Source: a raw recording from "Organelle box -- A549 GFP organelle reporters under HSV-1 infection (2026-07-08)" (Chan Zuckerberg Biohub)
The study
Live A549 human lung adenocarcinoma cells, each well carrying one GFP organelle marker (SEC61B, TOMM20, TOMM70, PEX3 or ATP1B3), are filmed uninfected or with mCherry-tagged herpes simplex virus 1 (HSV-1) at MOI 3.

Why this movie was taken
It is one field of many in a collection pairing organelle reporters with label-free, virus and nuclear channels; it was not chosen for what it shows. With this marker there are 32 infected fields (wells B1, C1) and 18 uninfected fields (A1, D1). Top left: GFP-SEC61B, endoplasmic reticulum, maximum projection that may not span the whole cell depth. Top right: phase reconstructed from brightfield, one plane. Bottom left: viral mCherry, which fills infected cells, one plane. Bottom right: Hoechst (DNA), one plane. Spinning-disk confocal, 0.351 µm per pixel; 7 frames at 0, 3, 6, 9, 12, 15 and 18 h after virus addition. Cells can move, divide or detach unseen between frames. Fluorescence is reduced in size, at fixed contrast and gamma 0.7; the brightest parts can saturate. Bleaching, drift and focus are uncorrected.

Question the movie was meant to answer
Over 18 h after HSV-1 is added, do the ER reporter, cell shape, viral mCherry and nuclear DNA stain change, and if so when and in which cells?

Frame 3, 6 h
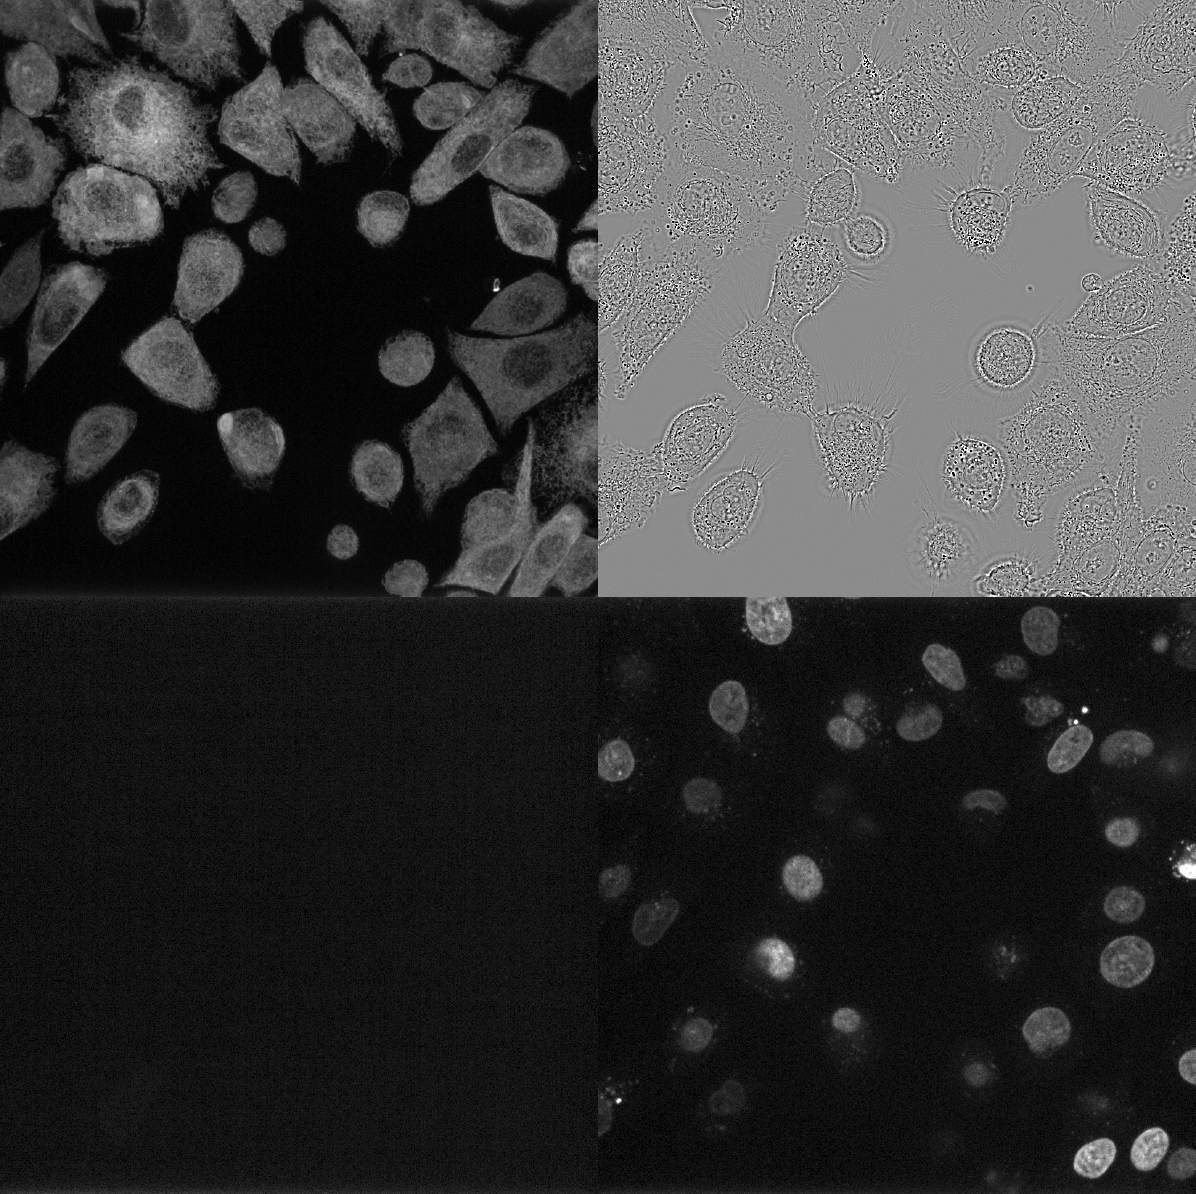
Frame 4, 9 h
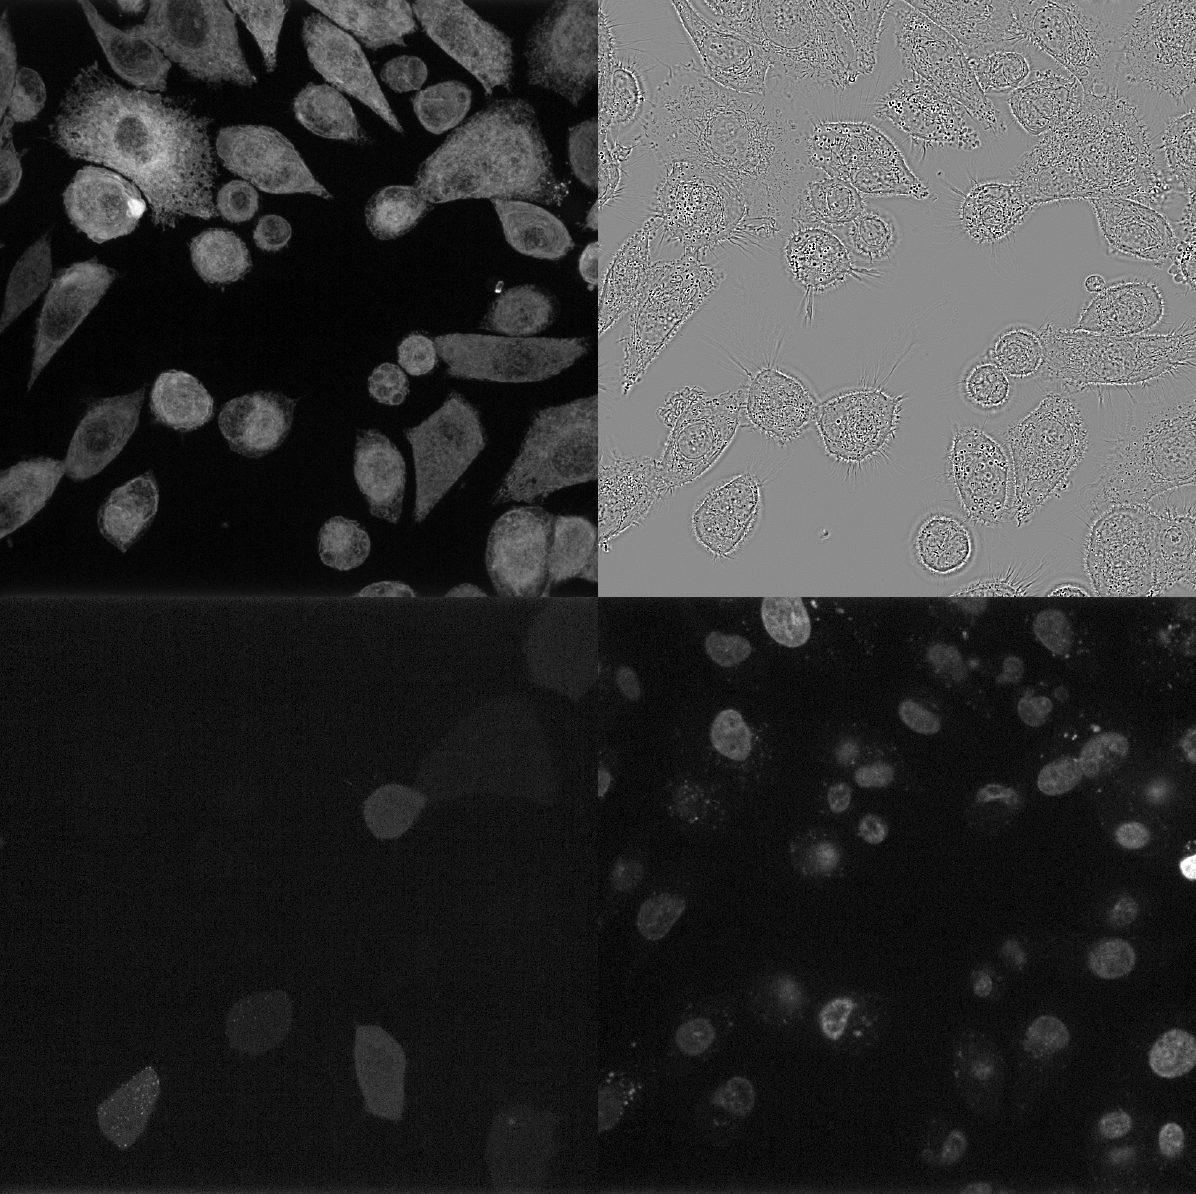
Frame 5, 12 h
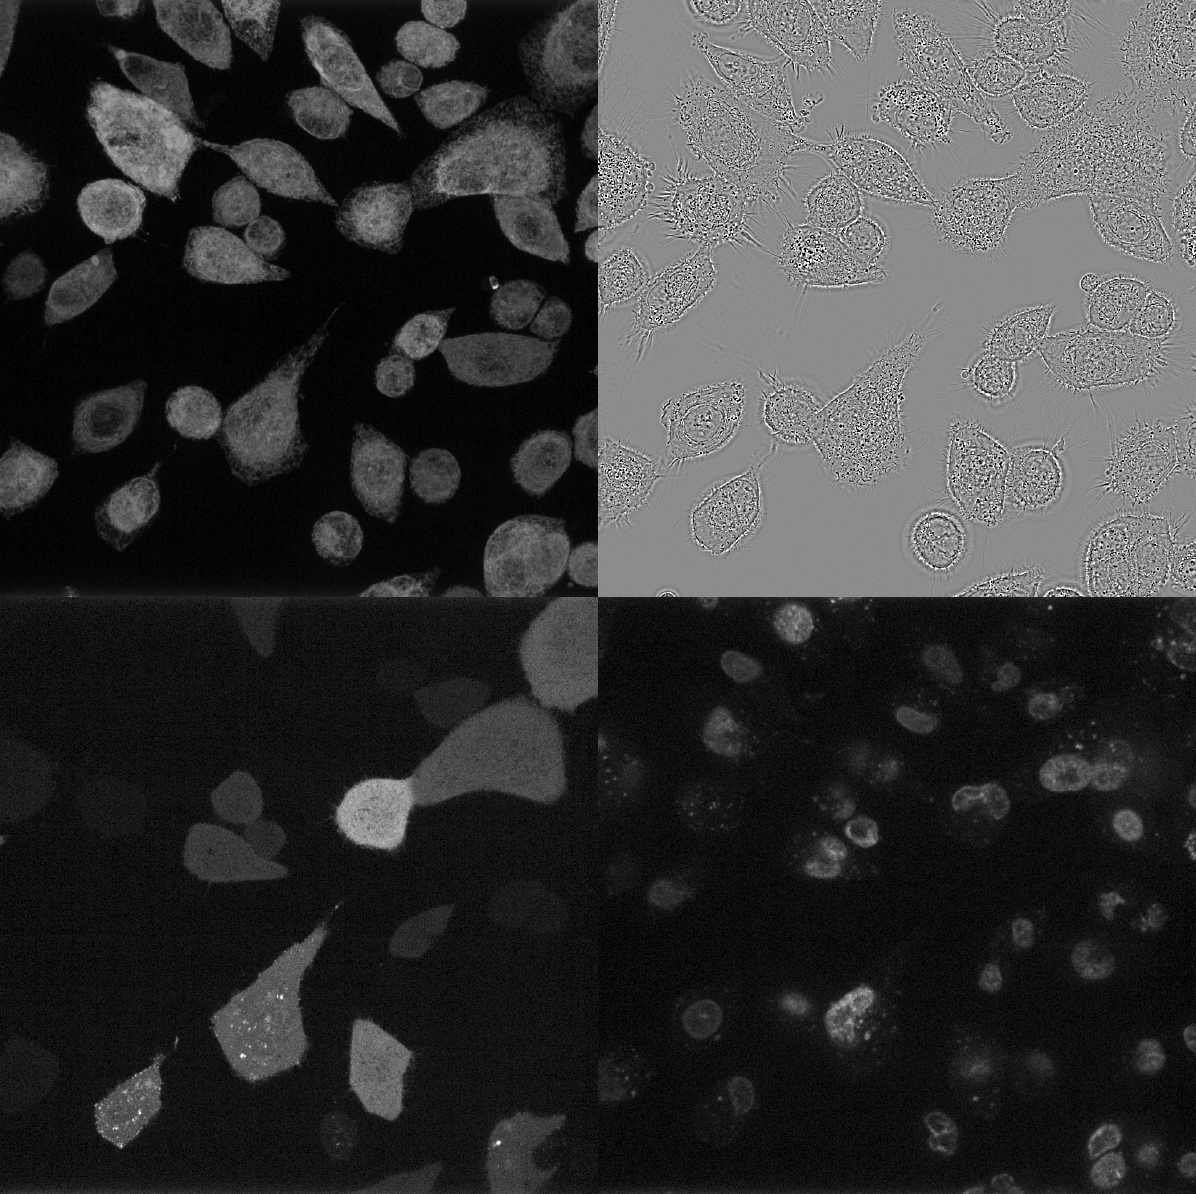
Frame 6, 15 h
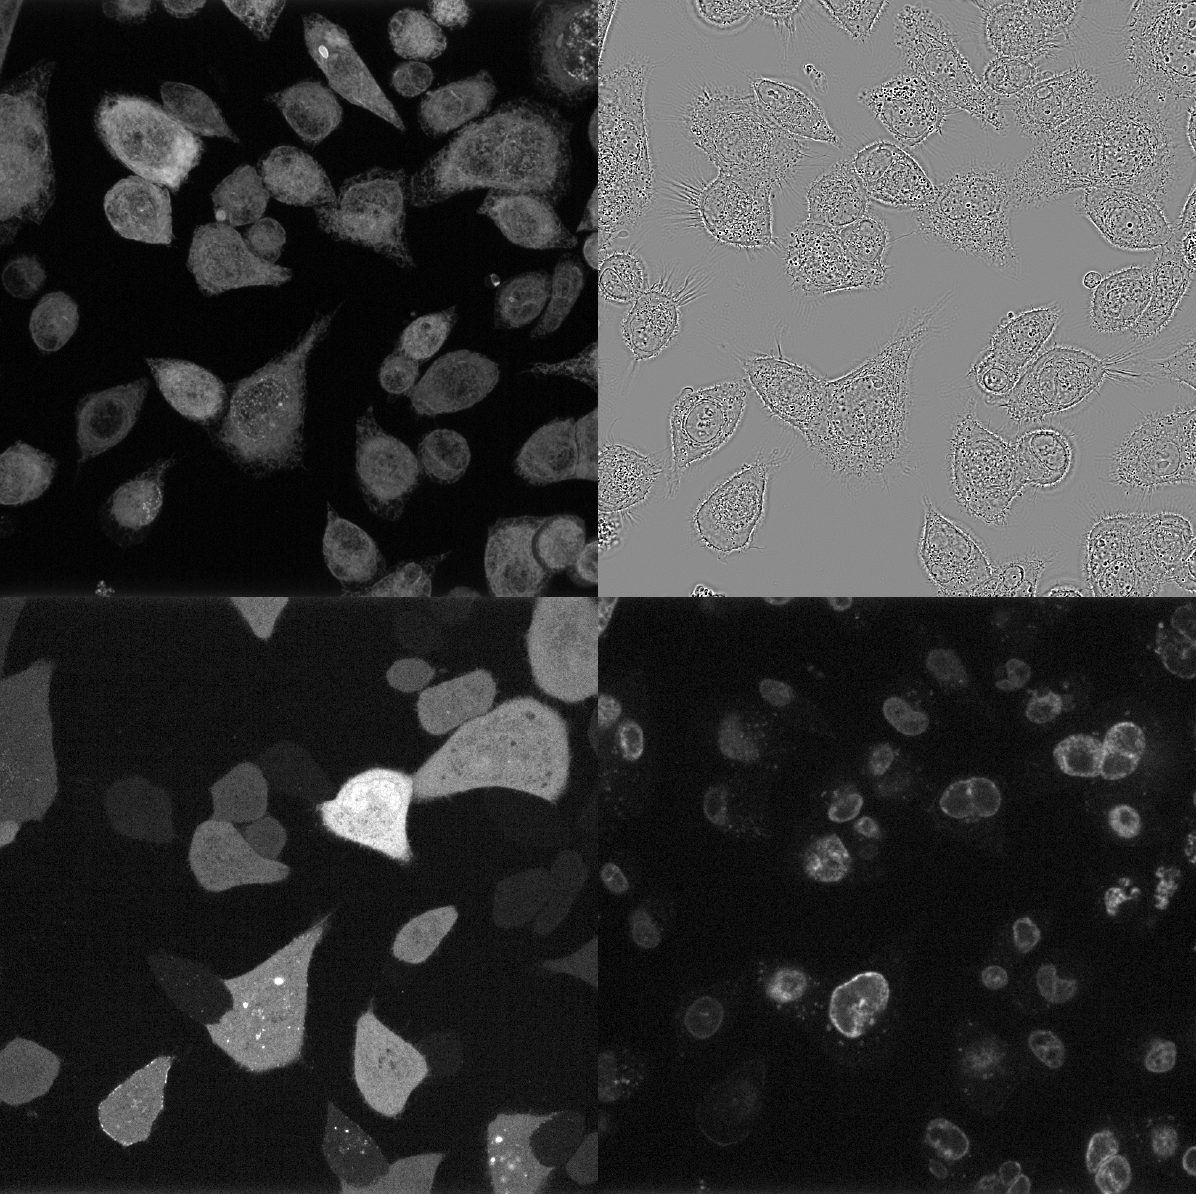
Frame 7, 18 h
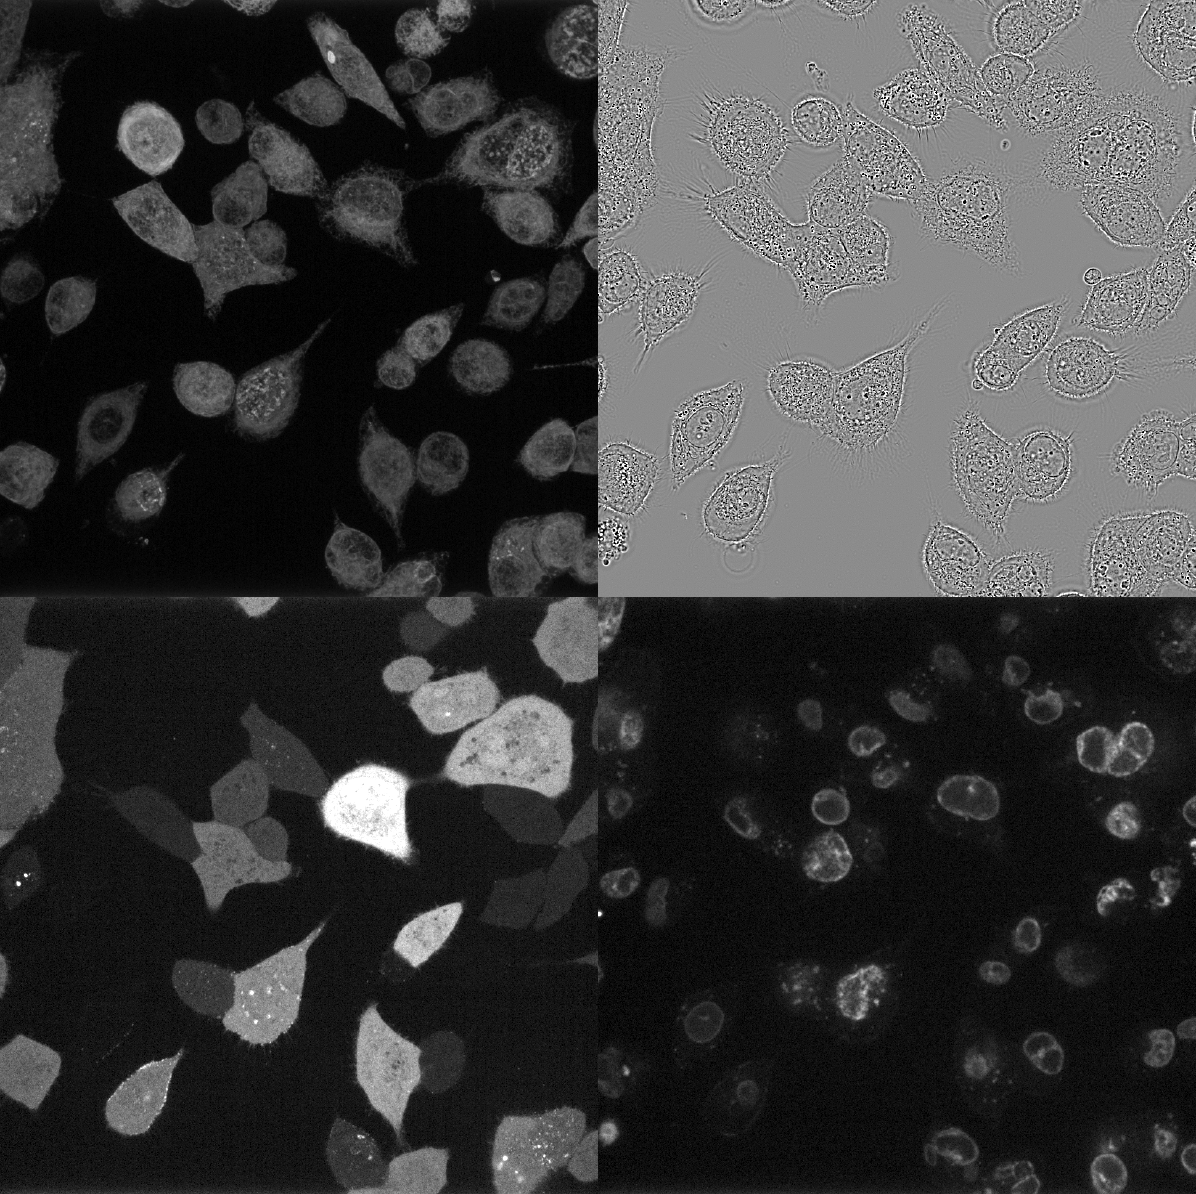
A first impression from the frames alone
SEC61B gathers into spots and short strands over nuclei whose DNA has moved to the rim, without tracking viral reporter level. Several mCherry-positive cells gather SEC61B into spots over the nucleus at 15 h, and by 18 h the large cell has bright spots and short strands. The brightest mCherry cell has none. The spots do not match mCherry puncta in the large or tailed cell, so bleed-through is unlikely. From other work, HSV-1 egress remodels the nuclear envelope, which is continuous with the ER. The spots could be envelope folds, ER pushed into nuclear grooves, or ER whorls above the nucleus; a projection cannot separate these.

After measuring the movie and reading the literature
ER marker clumps over nuclei of herpes-infected cells
Eighteen hours after herpes simplex virus was added, between one and two fifths of the nuclei measured in four infected fields (29 to 54 of 129) showed the ER marker in bright dots or short strands over the nucleus, against 0 to 3 of 96 in two uninfected fields; whether this membrane lies inside or on the nucleus is untested.

The deciding test cannot be run here: the GFP panel is a maximum projection, so whether the ER marker enters the nucleus or lies on it is unknown. No lamin, UL34, mutant or EM data exist in these movies. Everything below about mechanism is inference.

The observation itself is real. SEC61B, normally weaker over the nucleus, gathers into dots and then short strands over nuclei of several infected cells at 15-18 h. Counting high-contrast GFP peaks inside Hoechst masks, positive nuclei in the main movie go from 2/44 at 0 h to 13/37 at 18 h. The other three infected movies show it too (14/44, 12/24, 15/24); two uninfected movies do not (2/48, 1/48). Pooled at 18 h this is 54/129 against 3/96, or 29/129 against 0/96 with a strict cut-off. At 9 h, and at 12 h with the strict cut-off, the excess is not secure.

Several results limit this. The score favours dim cells: 8 of 25 positives in two fields have small absolute peaks like those of GFP-dim nuclei; the other 17 do not. Cytoplasmic graininess also rose before 12 h, so part of the change is cell-wide; from 12 to 18 h the nuclear density rose in all four fields and the cytoplasmic ring did not do so consistently. Peaks do not follow mCherry, which argues against bleed-through, but two GFP-dim nuclei remain unexplained.

The reader's 'not tracking reporter' is half right: no graded relation (rho 0.15, p 0.10), yet 52/115 reporter-positive against 2/14 reporter-negative nuclei. The brightest mCherry cell is just below the cut-off, not at zero. No relation to DNA-rim strength was found (rho 0.06), using a one-plane measure.

My best reading is folding of the ER-continuous nuclear envelope (about 55%), because the structures stop at the nuclear outline and one multinucleate cell has a full nucleus beside a nearly clear one. That last point is one clear cell. ER piled on the nuclear surface is the main rival (about 30%). The projection could create the apparent intranuclear position, though not by itself the difference from uninfected fields projected the same way; thinner or rounder infected cells were not matched. Full stacks exist in the archive.

Herpes-induced nuclear invaginations are known: KSHV expands both types, a review credits HSV with type II, and HSV-1 without ESCRT-III or Us3 function makes inner-membrane invaginations. One study found calnexin distribution unchanged. What is left is a live SEC61B view and its frequency in four fields: a new case of a known kind. Maeda 2017, on UL34 and ER architecture, was not opened.

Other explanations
1. ER sheets, whorls or vesicles piled above or below the nucleus, or outer nuclear membrane thickening without entry. About 30%. For: maximum projection; ring graininess rose too before 12 h. Against: sharp limit at the nuclear outline; one nucleus full beside a near-clear one in a single cell.
2. SEC61B-GFP mislocalised to the inner nuclear membrane or aggregated as protein. About 10%. For: single tagged marker. Against: strand shape only, which is weak.
3. Rounding, death or sparse culture. About 3%. Against: by eye, many rounded infected cells lack the spots (not counted); uninfected nuclei are rarely positive. No shape- or density-matched comparison was made, and infected fields are sparser.
4. Bleed-through, autofluorescence, saturation, focus or noise amplification. About 2% as a full explanation, though it could account for some weak positives (8 of 25 have heights of 0.04-0.07). Against: no correlation with mCherry; strong peaks of 0.10-0.40 in the rest; main-movie GFP maxima 243 and 220, below 255, at 15 and 18 h.

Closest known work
Nearest opened: PMC12548478 (passages read): KSHV lytic cycle increases Type I and II nucleoplasmic reticulum, partly by live imaging; it cites HSV-1 lamin-positive intranuclear protrusions resembling it. Same: herpesvirus-linked membrane in the nucleus. Differs: another virus; no SEC61B in the passages read; there the membrane was placed by EM, here it is not placed.
PMC9243388 (review, passages read): HSV induces type II nucleoplasmic reticulum, citing Stannard 1996 (original not opened).
PMC6107581 (passages read): HSV-1 with ESCRT-III depletion gives UL34/lamin puncta at the rim and in the nucleus and INM invaginations by EM; reports similar structures on Us3 loss. Differs: depletion or mutants, fixed cells.
PMC8146395 (passages read): review of INM invaginations on Us3 inactivation; lists Maeda 2017 on UL34 and ER architecture (PMC5446647, not opened, could contain this pattern).
PMC6681629 (passages read): Us3-null nuclear folds by EM.
PMC6406291 (passages read): no change in calnexin NE:ER ratio in HSV-1-infected HeLa; speaks against a general ER shift to the envelope, though a rim ratio may miss dots.
PMC9262197 (passages read): cryo soft X-ray tomography; mentions ER condensation around the nuclear rim.
PMC7948757, PMC12716837, PMC6080407: passages read, pattern not found in them.
PMC4181793 (abstract only): says herpesviruses induce nucleoplasmic reticulum.
Left as new: a live 3-hourly view with SEC61B in A549, its frequency in four fields, and one cell with unlike nuclei.

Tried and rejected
A first per-pixel score (above 0.15) was too loose: about 5% of pixels in normal nuclei passed; replaced by counting high-contrast peaks. A check gave no output. Hoechst co-location was not clear. Radial position did not separate surface from interior. Correlation with DNA-rim strength was null, with a one-plane measure and imperfect masks, so a need for DNA marginalisation was not tested. Correlation with GFP level was inconsistent between fields. Not done: per-cell tracking across fields, shape-matched controls, a count of multinucleate cells, a blinded visual count, the other fields. Maeda 2017 could not be opened within the call limit.

